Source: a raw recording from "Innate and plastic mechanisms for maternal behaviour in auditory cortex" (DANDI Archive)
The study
The authors image calcium in excitatory or inhibitory neurons of the auditory cortex of female mice during pure tones, recorded pup distress calls and calls morphed in tempo. They compare females with different experience of pups, asking how much cortical sensitivity to calls is innate and how experience and oxytocin shape it.

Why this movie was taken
It is one of many recordings collected to compare responses before and after co-housing with a mother and litter. This C57BL/6 virgin female is at baseline, before co-housing; she was later co-housed during playback of slowed calls. Two-photon imaging in vivo, one grey panel: a calcium indicator (type not recorded) in excitatory neurons brightens as calcium rises with firing. The session name lists calls j1a (non-prototypical), j8a and j6b (prototypical, with the most common interval between syllables). Sound times are not stored, so no change can be tied to a call. The clip is raw frames 691-924 of 1220, 59.14 s at about 3.9 frames per second, with a 3-frame (0.8 s) running mean, slight smoothing and fixed contrast. Motion and bleaching are not corrected, so shifts of the tissue can also change brightness. Scale not recorded; the picture may be rotated or mirrored. It was not selected for its content and may be uneventful.

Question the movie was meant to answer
Do excitatory neurons in a pup-naive female's auditory cortex change in calcium while prototypical and non-prototypical calls are played, and which cells, when and for how long?

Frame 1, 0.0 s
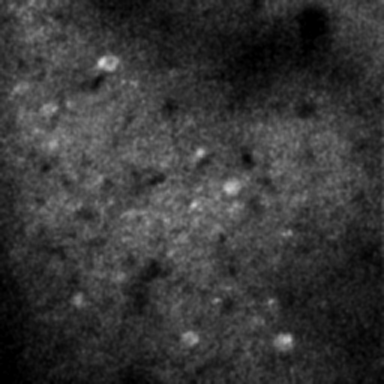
The excitatory neurons of this virgin female's auditory cortex carry a calcium indicator. When such a cell fires, voltage-gated channels admit calcium, the indicator brightens within a fraction of a second, and the signal fades over about a second or more as calcium is pumped out or buffered. Brightness is therefore a slow, smoothed proxy for spiking. In other work, auditory cortical excitatory cells respond sparsely to sounds, held in check by local inhibition. The question here is which cells respond to pup calls of typical or atypical tempo before she has lived with pups.

At this moment most of the population appears quiet or only dimly labelled. A handful of somata stand out from a diffuse haze of neuropil, the tangled dendrites and axons that also hold indicator. The brightest upper cell is a ring around a darker centre, as expected when indicator stays in the cytoplasm and out of the nucleus. Several others look filled, perhaps because they are cut off-centre or have indicator in the nucleus. Dark gaps are probably blood vessels, and the broad dim zone may be the shadow of a larger one above. One frame cannot separate recent firing from strong expression, so these bright cells are only candidates for activity.

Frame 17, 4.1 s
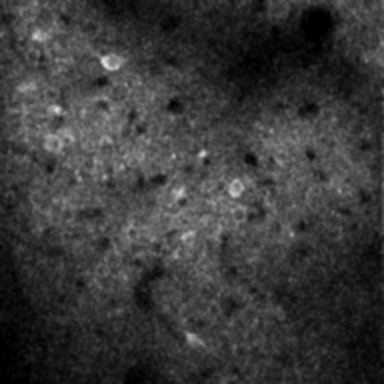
The tissue has probably shifted in depth and slid sideways by a fraction of a soma's width, so the cells now visible are partly a different slice of the population, and only the last quarter second offers a candidate firing event. The lower-right neuron dims from about 1.3 s and is essentially gone by 2.8 s, a pace that calcium clearance could explain. But its lower neighbour changes from a round soma to a tapered profile over the same seconds, perhaps a pyramidal cell cut near the base of a dendrite. Calcium cannot reshape a cell, and new vessel gaps also open elsewhere.

The upper ring-shaped neuron dims, then roughly doubles in brightness at 4.1 s, when several other somata also become crisp but gain less. Steadier tissue or a better-centred plane explains the shared sharpening, but the size of this cell's rise suggests that it is also starting to fire.

The central neuron, which looked filled earlier, now shows a dark centre, so its indicator is largely excluded from the nucleus; off-centre sectioning or motion blur probably hid this.

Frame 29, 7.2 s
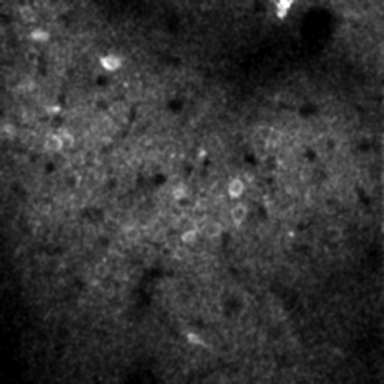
The upper ring-shaped neuron probably fired a burst of spikes, the first convincing calcium event here. By 4.6 s its soma saturates, hiding the dark nucleus, and a dendrite lights up; it then loses about half its added signal over 2 s, the nuclear gap returning, as expected when calcium is cleared. It is still well above its earlier level at 7.2 s. Nearby vessel gaps hold their positions, and the central neuron changes far less, so a depth shift alone explains this poorly.

Two structures to its left brighten at the same time and dim by about 5.6–6.1 s. One is a compact cell body near the field's edge; the other is a curved neurite draped over a ring-shaped cell, whose own soma changes little. Shared input or network drive could explain the coincidence, or the neurite may belong to one of the active cells. Whether a call supplied the drive cannot be told.

A structure beside the large vessel, cut by the field's edge, is dimly outlined at 6.1 s, then brightens about threefold in place by 6.7–7.2 s. The surrounding tissue changes little, so it is probably another neuron firing. Faint rings sharpening below the central neuron fit a small focal shift.

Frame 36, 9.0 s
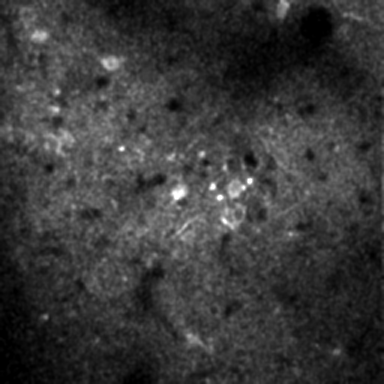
A group of neurites and one soma around the central neuron probably fills with calcium in the last half second. Around 8.2 s several ring-shaped cells blur, and the central neuron loses its dark nucleus without becoming much brighter, which fits a brief cut nearer its top or bottom rather than firing. The rings recover before the event starts.

From 8.7 to 9.0 s the soma to the left of the central neuron saturates, while bright points appear around the central neuron along with a curved process below. These points are probably dendrites cut crosswise, from one or more strongly firing cells above or below the plane. The ring-shaped cell below the central neuron also brightens along its lower rim. Isolated points light up far from this group as well, and the neuropil brightens by roughly a tenth, so a wider set of processes probably takes part. Nearby vessel gaps barely change during this rise, favouring calcium entry. The central neuron itself shows no comparable rise.

The structure at the field's edge fades steadily from about 7.4 s, before the blur, and loses about half its signal by 8.7 s. Its outline stays in place, so firing followed by calcium clearance is the simpler reading.

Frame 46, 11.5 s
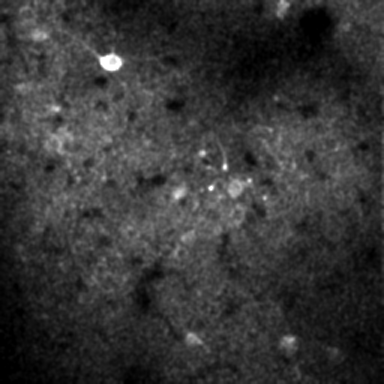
The upper ring-shaped neuron probably fires a second burst, about 7 s after its first. Between 11.0 and 11.5 s its cytoplasm saturates around a still-dark nucleus and a dendrite lights up again, while its left-hand neighbours barely change. Structures that brightened with it the first time are therefore not obligatory partners.

The central cluster's calcium event peaks around 9.5 s and then declines. The soma left of the central neuron fades gradually over about 2 s while staying in place, as expected when pumps and buffers clear calcium. The curved process and bright lower rim fade within about 1 s, which fits faster clearance from thin processes. A thin neurite now runs into one of the bright points, supporting the idea that these are obliquely or crosswise cut dendrites; their parent cell remains unidentified.

The lower-right neuron probably fires as well. From 9.5 to 10.5 s its nearly invisible soma becomes bright and a process below it lights up, fading again by 11.5 s. The tapered neuron beside it keeps its shape meanwhile, so the plane has not simply returned to its starting depth. A bright point at the lower edge of the field rises and falls with it. The structure beside the large vessel also brightens a second time, peaking near 10.5 s.

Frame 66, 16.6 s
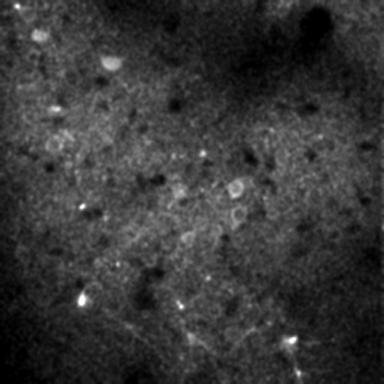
A largely different set of neurons and neurites probably fires near the end of this interval. Between 15.9 and 16.6 s, a compact body beside a ring-shaped cell at the lower left saturates, fine processes appear around the tapered neuron, and the lower-right neuron, nearly lost since about 13.3 s, returns with a bright core and neurites. The tissue around these cells looks much as it did at 15.1 s, when they were dark, so calcium entry explains them better than movement. Some fine processes may still have entered with a small focal change.

The upper neuron's second burst saturates its whole soma at about 11.8–12.5 s, and much of it stays saturated for about 2 s, against less than 1 s in the first event. It then fades over about 4 s. More spikes or prolonged firing could explain the longer plateau. Its filled profile at 16.6 s, when already dim, probably reflects an off-centre cut.

The cell below the central neuron carries a bright, wedge-shaped spot on its lower rim from 13.3 s, about three times brighter than just before, which fades by about 16 s. Its neighbours look alike before and during it, so calcium is the likely cause, either in the rim or in an overlapping cell. The central neuron still shows no clear event.

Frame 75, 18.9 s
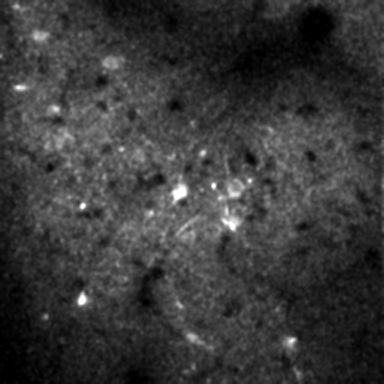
Two groups are active in quick succession, the scattered set first and then the central group. The lower-left and lower-right neurons stay bright from 16.6 s, with a further rise in the lower-left cell to 17.9–18.4 s. The far-left body joins them, brightening several-fold between 17.4 and 18.4 s, as bright points strengthen near a vessel gap and around the tapered neuron. The brief dip of the lower-left cell around 17.2–17.4 s may be focal, but the surrounding tissue matches before and after, so the sustained brightness is probably calcium. The far-left cell's later start suggests related drive rather than a strictly simultaneous burst.

The central group of neurites and somata then probably fires together again, about 10 s after its first event. Between 18.4 and 18.9 s the soma left of the central neuron saturates, bright points and the curved process reappear, and the lower rim of the cell below the central neuron flares. The left soma was already dimly visible in place and nearby vessel gaps hold, so calcium entry explains its rise best. The same set returning suggests shared input or processes of one cell.

The central neuron's ring brightens by about a third at 17.7–17.9 s and fades before the group fires, perhaps a small event of its own.

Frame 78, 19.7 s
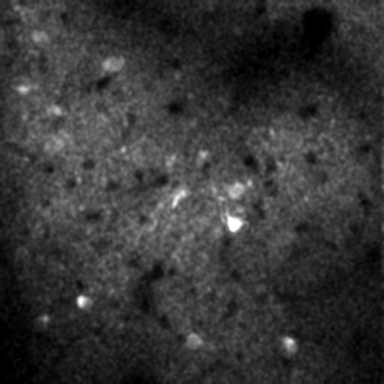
The pyramidal-shaped neuron just below the central cell probably holds high calcium from firing, and the imaged plane is moving into its soma. What was a bright rim at 18.9 s becomes a compact, saturated triangular soma by 19.5 s, with fine processes converging on its upper corner. Calcium may still be rising, but saturation hides this and the change of shape points to depth. These processes run toward the bright points beside the central neuron, so some of those points are probably this cell's dendrites. The "lower rim" I assigned to the ring-shaped cell may instead have been the edge of this separate neuron.

The soma to the left shrinks to a slanted process by 19.7 s, too large a change of shape for calcium clearance alone. The curved process disappears while the tapered and lower-right neurons become rounder, as expected from the same depth shift. The left soma's fading therefore cannot time the end of its firing.

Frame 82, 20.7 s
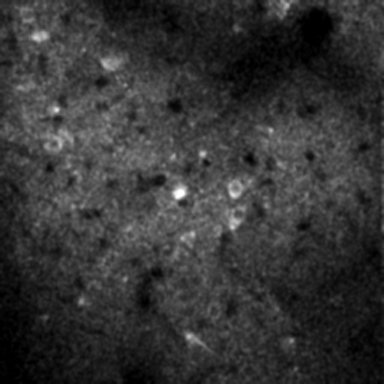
The neuron left of the central cell probably still holds high calcium about 2 s after its event began. As the imaged plane moves back, its slanted process broadens at 20.0–20.2 s into a round, saturated soma by 20.5 s. Its apparent fading at 19.7 s was therefore mostly movement, and the slanted process is probably its own proximal dendrite. Renewed firing could also contribute.

The triangular neuron shrinks over the same second to a dim wedge beneath the ring-shaped cell, whose dark nucleus reappears. This supports two overlapping neurons and shows that the "lower rim" was largely the triangular cell's edge. Because its profile shrinks, the dimming cannot be timed as calcium clearance.

The tapered neuron regains its dendrite-like process. The lower-left and lower-right somata are far dimmer at 20.5–20.7 s than at 18.4 s, although the surrounding tissue has largely returned to how it looked then. Much of their fading is therefore probably calcium clearance, with depth adding to its speed. The structure beside the large vessel reappears at 20.5 s as the plane moves back, so its new brightness could come from movement as well as firing. The central neuron sharpens into a ring without a clear calcium event.

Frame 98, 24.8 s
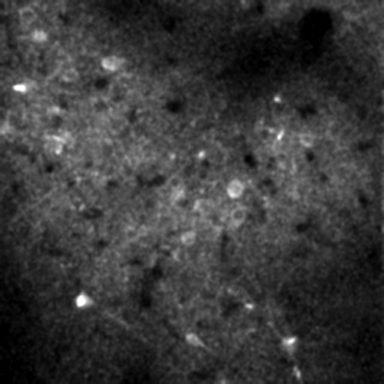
The scattered set of neurons probably fires again near the end of this interval, after calcium clears from the central group. Between 24.1 and 24.8 s the lower-left soma goes from barely visible to saturated, with a faint neurite nearby. The lower-right neuron brightens along with processes above and below it, and the far-left body and points across the right side flare. The tapered neuron and main vessel gaps change little, favouring calcium entry. Much of this set was active from 16.6 to about 20 s, so it recurs after about 8 s. Shared network drive is possible, but the structure beside the large vessel vanishes as new rings appear, so depth changed a little too.

The soma left of the central neuron is clearly dimmer at 23.6 s than at 20.7 s, although neighbouring profiles nearly match. This supports true calcium clearance over about 3 s. The triangular cell's bright wedge has also gone. The central neuron shows no clear event.

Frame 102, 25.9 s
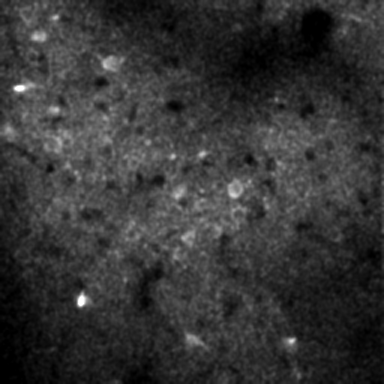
The scattered set of neurons has probably passed its calcium peak, but two somata stay loaded. The lower-left and far-left cells remain bright throughout, partly saturated, which hides any early decline, although the lower-left profile narrows. The lower-right neuron is brightest around 25.1 s and clearly dimmer by 25.9 s.

The fine processes lose their signal sooner: the lower-left neurite peaks near 25.1 s and is gone by 25.6 s, while the right-side points fade from 25.3 s. Thin dendrites, with more membrane per volume, generally clear calcium faster than somata. A depth shift may contribute, as an upper-left ring disappears and a vessel segment sharpens at the left edge. However, the tissue has moved back and forth like this every couple of seconds without showing those points, so firing remains their better explanation.

The curved neurite over the ring-shaped cells left of the upper neuron lights up near 25.1 s and fades by 25.9 s. The upper neuron shows no strong event now, so the two are not obligatory partners.

A short process emerges from the far-left body by 25.6 s, so it is probably part of a neuron cut near a dendrite. The central neuron and its left neighbour show no new event.

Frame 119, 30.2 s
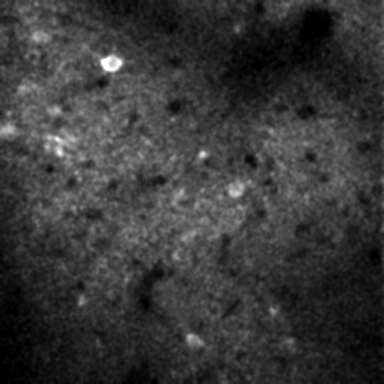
The far-left and lower-left neurons have cleared most of their calcium, and the upper ring-shaped neuron probably fires twice. Both loaded somata fade over about 2–3 s. At 28.7 s the tapered and lower-right neurons and the vessel segment at the left edge look much as they did at 25.9 s, so the plane nearly matches and the loss of calcium is probably real. The lower-right neuron dims at 27.4 s, recovers by 28.7 s and dims again, so these swings may be mostly depth.

The upper neuron more than doubles in brightness between 27.1 and 27.9 s around its dark nucleus, then falls to about a third of that rise within a second, while the tissue around it looks the same. This is a clear but short event, probably a small burst. The neuron brightens again from 29.9 s and saturates around its nucleus by 30.2 s, as a stronger burst begins.

To its left, the curved neurite draped over the ring-shaped cells lights up as a row of bright points by 30.2 s, while a body at the field's edge brightens. They also shared bright moments with the upper neuron near 5 s, which suggests related input, although changed profiles show that depth also contributes.

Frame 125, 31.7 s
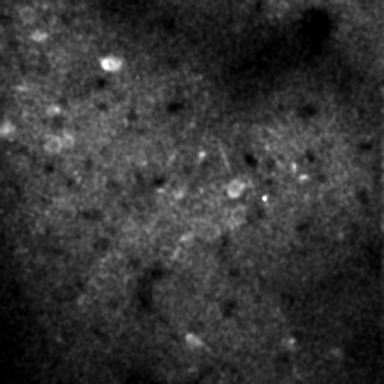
The upper ring-shaped neuron reaches the peak of its strong calcium event and begins to clear it. Its soma saturates through the nucleus at about 30.7 s while a dendrite lights up, then dims, the nuclear gap returning by 31.5–31.7 s. It keeps its place and outline, so firing followed by calcium removal by pumps and buffers explains this better than movement.

The bright points to its left join by 30.7 s into a curved neurite draped over a ring-shaped cell. This neurite fades by 31.5 s, leaving two adjoining rings, so the process rather than the cells beneath it was active. The body at the field's edge peaks around 30.7–31.0 s and dims over the next second. Shared firing is possible, but vessel gaps also change shape, so depth contributes.

Near the central neuron, a thin straight process and several points appear by 30.7 s and persist. They could be active dendrites or ones moved into the plane. The central neuron brightens only modestly as neighbouring rings sharpen, which favours focus over firing.

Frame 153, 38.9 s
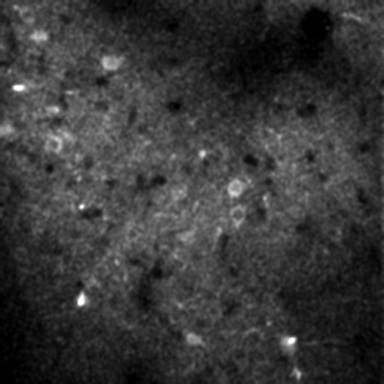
The scattered set of neurons probably fires again, with the lower-left cell also showing a separate event beforehand. That soma is saturated at 33.0 s, dimmer by 34.1 s and no longer distinct by 35.3 s, while the lower-right neuron brightens little and the far-left body stays dark. It brightens again from 36.9 s, about 2 s before its partners; the lower-right neuron follows by 38.7 s and the far-left body by 38.9 s, as fine processes light up beside and below the lower-right cell. The recurring set suggests shared input, but the lower-left cell can evidently be active without its partners and can lead them. Depth still contributes: a ring beside it comes and goes, the tapered neuron loses its process, and the ring below the central neuron sharpens.

The upper neuron brightens by about a third at 33.3–33.8 s, probably a small further burst, then clears most of its calcium by about 36.6 s. The left-edge body rises with it and peaks near 34.1 s, supporting related drive. Near 38.7 s that body brightens again while the upper neuron gains much less. Most of the points and the straight process near the central neuron are gone by 33.0 s, consistent with rapid dendritic clearance or movement. The central neuron shows no clear event.

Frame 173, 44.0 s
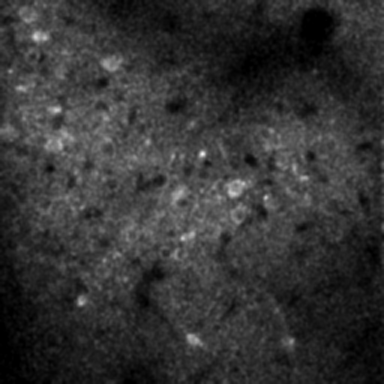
The scattered set of neurons stays calcium-loaded for several seconds, probably through a second burst, then clears. The far-left body peaks at about 39.2–39.7 s, and the lower-left soma stays bright until about 42.2 s. All three cells dip at 40.2–40.7 s and recover by 41.5–42.0 s. The lower-right neuron gains by nearly half and the process below it more than doubles, with a bright point at the lower edge of the field. The tapered neuron and surrounding tissue look alike at 40.5 and 42.2 s, so renewed firing explains the recovery better than depth, although small focal swings continue. All three then fade markedly by 44.0 s, supporting real calcium loss. The lower-left soma's long plateau therefore probably reflects repeated firing, with saturation concealing its true peaks.

The upper neuron shows no strong new event, so this set can be active without it. By 44.0 s small points appear to the right of the central neuron and its rim becomes uneven. New dendritic calcium is possible, but nearby profiles also change, favouring focus for the central cell itself.

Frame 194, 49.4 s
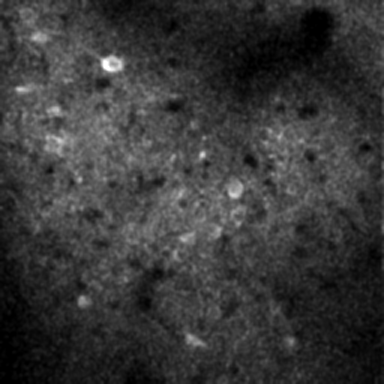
The scattered set of neurons fires together again, about 7 s after its last joint onset, and the upper ring-shaped neuron fires only once their calcium has largely cleared. Between 45.1 and 45.8 s the far-left body and lower-left soma saturate while the lower-right neuron brightens with a short process below it. A small cell between the upper neuron and the large vessel brightens at the same time, peaking near 45.3 s. The tapered neuron and main vessel gaps change little, so calcium entry explains this well. Its recurrence strengthens the case for shared input, though whether calls drive it cannot be told.

The far-left body is much dimmer by 47.6 s; the lower-left and lower-right cells follow by 48.6 s. This clearance, without the previous several-second plateau, suggests a shorter burst.

The upper neuron shows no rise during that event, then brightens sharply between 48.9 and 49.4 s around a still-dark nucleus, with a dendrite visible. This further event again separates its activity from the scattered set's.

The central neuron becomes filled without brightening, which favours an off-centre cut. The points beside it are mostly gone by 45.1 s, leaving their calcium origin unproven.

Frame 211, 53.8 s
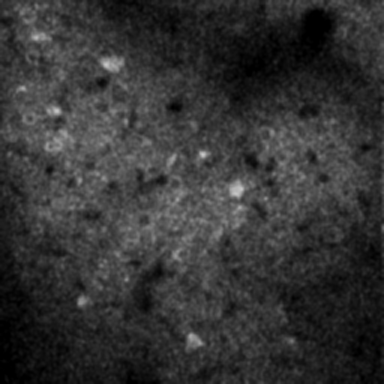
The upper ring-shaped neuron peaks at about 49.7–50.0 s and clears calcium over the next 3 s, though not smoothly. Its soma dims quickly to about 51 s, then becomes filled and slightly brighter at 51.5–51.7 s before fading again. Nearby profiles blur at that moment, so this bump probably reflects an off-centre cut, although a few extra spikes could contribute.

Around 49.7–50.2 s the curved neurite over the ring-shaped cells lights up again, with the left-edge body, points near the central neuron and a process at the upper border. Most fade by 50.9 s while the main vessel gaps hold, so brief dendritic calcium entry is plausible. A similar combination accompanied the event near 30 s, which supports related drive, although depth could contribute.

Part of the central group probably fires weakly at 52.2–53.0 s. The soma left of the central neuron roughly doubles in brightness, and two bright points reappear beside the central neuron where they lay during the group's earlier events, with a short bright segment below. The end of this event cannot be timed as clearance, because by 53.8 s new rings appear and the tapered neuron turns triangular. The central neuron's filled, slightly brighter profile probably reflects that same shift. The scattered set shows no clear new event.

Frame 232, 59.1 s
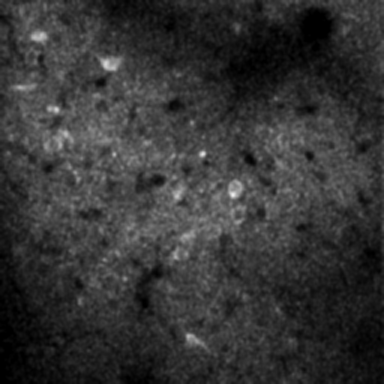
A neuron below and to the left of the central group fires the most distinct calcium event of this interval. Its dim profile at 54.8 s is already bright at 55.0 s and saturated by 55.6 s, with a thin process rising from it. By 56.3 s it is a bright ring around a dark nucleus, and by 58.4 s only a faint ring remains in place. The tapered neuron and main vessel gaps change little during the rise, favouring a brief burst followed by calcium clearance over about 2 s, faster than the upper neuron's decay after its larger bursts.

The wedge beneath the ring-shaped cell, probably the triangular neuron's edge, flares with a fine process at 55.6 s and fades over the next 1–2 s. Shared input is possible, but the left soma brightens only slightly, so the earlier central group does not fire as a whole.

A weaker, scattered event follows at 57.6–58.4 s. The upper neuron gains by nearly half, a ring-shaped cell above it and a small cell near the large vessel brighten, and the two right-side points that flared with the scattered set near 25 s return. The set's three somata themselves show no clear joint event for about 13 s after their last one, and the central neuron regains its dark nucleus without firing clearly. Sparse, changing groups of neurons are therefore active, but call-driven and spontaneous firing cannot be separated here.

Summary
Excitatory neurons admit calcium when they fire, then pumps and buffers remove it, so each burst appears as a quick rise and a decay lasting seconds. Most of this population shows no clear event, while a few neurons are repeatedly active. The upper ring-shaped neuron gives the clearest signals: five events, peaking near 4.9, 12, 27.9, 30.7 and 49.8 s, with smaller rises near 33.8 and 58 s. A scattered set (far-left, lower-left and lower-right neurons) is active from 16.4 to 20 s, from 24.6 s, from 37 to 43 s in what is probably two bursts, and from 45.6 s. Its members can also act alone: the lower-right cell near 10.5 s and the lower-left near 33 s. A central group of somata and dendrites probably fires around 9.5 and 18.9 s, and weakly in part at 52.5 s; its triangular cell is probably also active at 13.3–16 s. A neuron below and to its left fires at 55.6 s. The central neuron stays visible without a clear event. The plane differs strongly in the first 4 s, then swings slightly every 2–2.5 s or so, with larger excursions near 12, 19.7 and 21.8 s, so some smaller changes remain uncertain.

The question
The movie answers this partly. Some excitatory neurons in this pup-naive female do change in calcium, sparsely and in different groups, usually for about 2–4 s; the lower-left cell stays loaded for about 6 s around 37–43 s, probably through repeated bursts. The frame at 11.5 s shows the upper neuron's second burst; 24.8 and 38.9 s show the scattered set; at 59.1 s these cells are mostly dim. Without sound times, the movie cannot show whether any event followed a call, or whether typical and atypical tempos differ. Spontaneous firing could explain everything seen. Uncorrected movement also prevents a reliable count of responding cells.

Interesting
1. The three scattered neurons brighten together repeatedly (pairwise correlation about 0.6–0.8), apart from the upper neuron (about −0.2 to −0.5), and the lower-left cell leads the far-left by 1–2 s in two of four episodes. They may form an ensemble sharing input. I am fairly confident that it is calcium, as surrounding tissue matches before and during several episodes. Onsets lie about 7–12 s apart; a sound schedule or slow spontaneous network activity could each produce this. Aligning traces with the sound log and with silence would decide.

2. The upper neuron's larger events stay bright longer, with about 2 s of near-saturation in the second event against less than 1 s in the first. Once below saturation, its signal falls over about 1.5–2 s after the larger bursts, and in under 1 s after the small event at 27.9 s. Spike number and duration probably set the difference, rather than altered clearance; that cause is a guess, because saturation hides the peaks. Simultaneous electrical recording, with an unsaturated display, would test it.

3. A curved neurite and a body at the field's edge often light up with the upper neuron (near 5, 30 and 50 s), but the neurite also does so near 25 s without it. Related input or dendrites of one active cell are possible. My confidence is low, because depth affects these thin profiles. Volumetric imaging with a calcium-independent marker would separate shared firing from movement.

